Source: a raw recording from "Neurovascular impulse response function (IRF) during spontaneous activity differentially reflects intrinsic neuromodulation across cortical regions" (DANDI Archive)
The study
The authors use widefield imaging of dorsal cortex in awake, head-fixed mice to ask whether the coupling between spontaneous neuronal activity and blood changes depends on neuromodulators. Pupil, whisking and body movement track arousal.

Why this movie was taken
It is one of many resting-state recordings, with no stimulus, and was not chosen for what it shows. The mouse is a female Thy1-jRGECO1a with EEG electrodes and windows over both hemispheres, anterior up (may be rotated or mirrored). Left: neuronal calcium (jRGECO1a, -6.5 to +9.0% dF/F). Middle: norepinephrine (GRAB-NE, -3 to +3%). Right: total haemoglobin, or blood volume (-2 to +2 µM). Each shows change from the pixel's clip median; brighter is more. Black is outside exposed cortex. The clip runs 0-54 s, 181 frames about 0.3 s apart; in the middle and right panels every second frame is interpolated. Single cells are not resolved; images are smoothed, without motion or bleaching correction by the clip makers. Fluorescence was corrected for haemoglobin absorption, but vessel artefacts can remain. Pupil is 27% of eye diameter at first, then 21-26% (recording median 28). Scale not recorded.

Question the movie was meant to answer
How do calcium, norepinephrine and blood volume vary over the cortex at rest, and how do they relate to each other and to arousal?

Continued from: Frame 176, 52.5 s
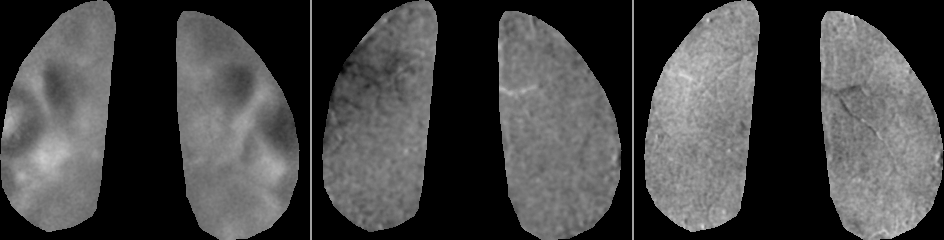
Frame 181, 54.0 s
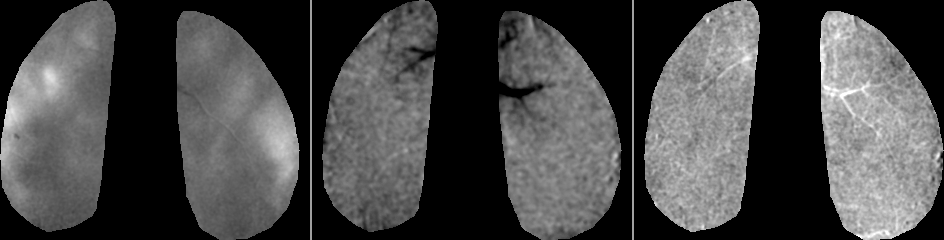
Pyramidal networks pass activity from lateral to central cortex and back. After suppression at 52.8 s, lateral to posterolateral cortex on the dominant side fires strongly at 53.1 s, beside anterolateral silence. Activity shifts centrally in both hemispheres by 53.4 s and forms paired foci at 53.7 s. By 54.0 s central cortex has quietened and lateral sites fire on both sides, with an anterolateral focus on the dominant side. Shared thalamic or callosal drive could coordinate these exchanges without fixing their direction.

Blood volume shows no clear focal rise after the 53.1 s burst, but medial pial vessels fill, especially opposite the dominant side. Dilation or changing venous volume could contribute.

GRAB-NE in those vessels turns dark as haemoglobin brightens, and the oblique vessel also darkens in calcium. This shared pattern strongly favours residual absorption. Surrounding GRAB-NE sinks below median, lowest at 53.4 s, while blood is raised and calcium bursts continue, so a norepinephrine surge is unlikely to drive these bursts.

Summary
In awake resting cortex, pyramidal networks fire spontaneously, local activity can dilate arterioles after a delay, and norepinephrine from widely branching locus coeruleus axons may modulate both. Calcium bursts and silences lasting about 0.3-1 s took turns among anterolateral, lateral, posterolateral and central territories. Anterolateral cortex was almost perfectly mirrored across the hemispheres (r = 0.90) and central cortex strongly (0.78), fitting callosal or shared thalamic drive; lateral cortex less so (0.56), with one-sided bursts (26.4, 30.3, 45.9 s). The most widespread silence, at 28.2 s after the 27.9 s burst, came around the stillest moments and resembles a down state at low arousal. Central cortex was most active at 18.9-19.8 and 38.7-40.5 s, near the clip's highest whisking.

Blood volume rose and fell mostly over broad areas. Local increases followed calcium by about 0.9-1.5 s, clearest in central cortex (28.8-30.0, 39.6-40.8 s) and present anterolaterally (7.8, 37.8-38.4, 49.8 s), probably through arteriolar dilation; most lateral bursts left little. GRAB-NE changed broadly, often opposite to blood volume. Vessel patterns, bright at 36.9 s and dark at 54.0 s, show that residual absorption or movement contaminates it.

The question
The movie answers partly. Calcium is regional and fast, while about three-quarters of the variation in both GRAB-NE and blood volume is shared across the cortex. Local calcium leads local blood by about 0.9 s, most reliably in central cortex (r about 0.6). GRAB-NE and blood volume are opposed (r = -0.55), as constriction would predict, but at zero lag and without GRAB-NE leading; at 13.8 s both were low and at 24.6 s both raised. Imperfect haemoglobin correction is a serious alternative. Arousal varied little: a small bout of movement at 38-42 s brought whisking up and the pupil to 26%, with central activity, local dilation and then the highest GRAB-NE levels. Over 2 s averages GRAB-NE followed pupil size (r = 0.71), but in a control mouse a mutant sensor that cannot report norepinephrine did so too (r = 0.87) and fluctuated as much (0.7 against 0.6% s.d.). These GRAB-NE changes therefore cannot be read as norepinephrine without such controls; in other mice, widefield GRAB-NE1m responses resembled those of inert GFP (PMC12119086). One short clip cannot establish dependence on norepinephrine.

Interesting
1. Central activity often followed or alternated with activity at the lateral rim (42.6-43.8, 53.1-54.0 s), yet over the whole clip the two were nearly uncorrelated. Once shared activity is removed, central cortex opposes anterolateral cortex most (r about -0.5) and lateral cortex weakly. Thalamic switching or inhibition could cause this, but removing a common signal also favours negative values. Confidence is moderate for the pattern, low for the mechanism. Lagged partial correlations over whole recordings, with the EEG, then silencing one territory or its thalamic input, would test it.

2. Lateral sequences ran posteriorly at 36.6-37.8 and 48.9-49.5 s but apparently anteriorly at 46.2-48.3 s, and over the clip neither anterolateral nor lateral cortex consistently led. Regions may simply fire in turn. Confidence in travelling activity is low at 0.3 s sampling. Faster imaging with optical-flow analysis, and whisking video to detect sensory triggers, could separate these.

3. Central bursts were followed by a larger local blood rise (mean about 0.46 µM at 1.2 s, 8 events) than anterolateral (0.19) or lateral ones (about 0.13 at 0.6 s), although lateral calcium peaks were no smaller. Vascular responsiveness may differ by region. Alternatively, the strongest central dilations followed activity lasting or recurring for over a second, partly during movement, whereas lateral bursts were brief and followed by silence. Confidence is moderate. Regional response functions and optogenetic stimulation matched in size and duration, with arteriole diameters measured by two-photon imaging, would distinguish them.

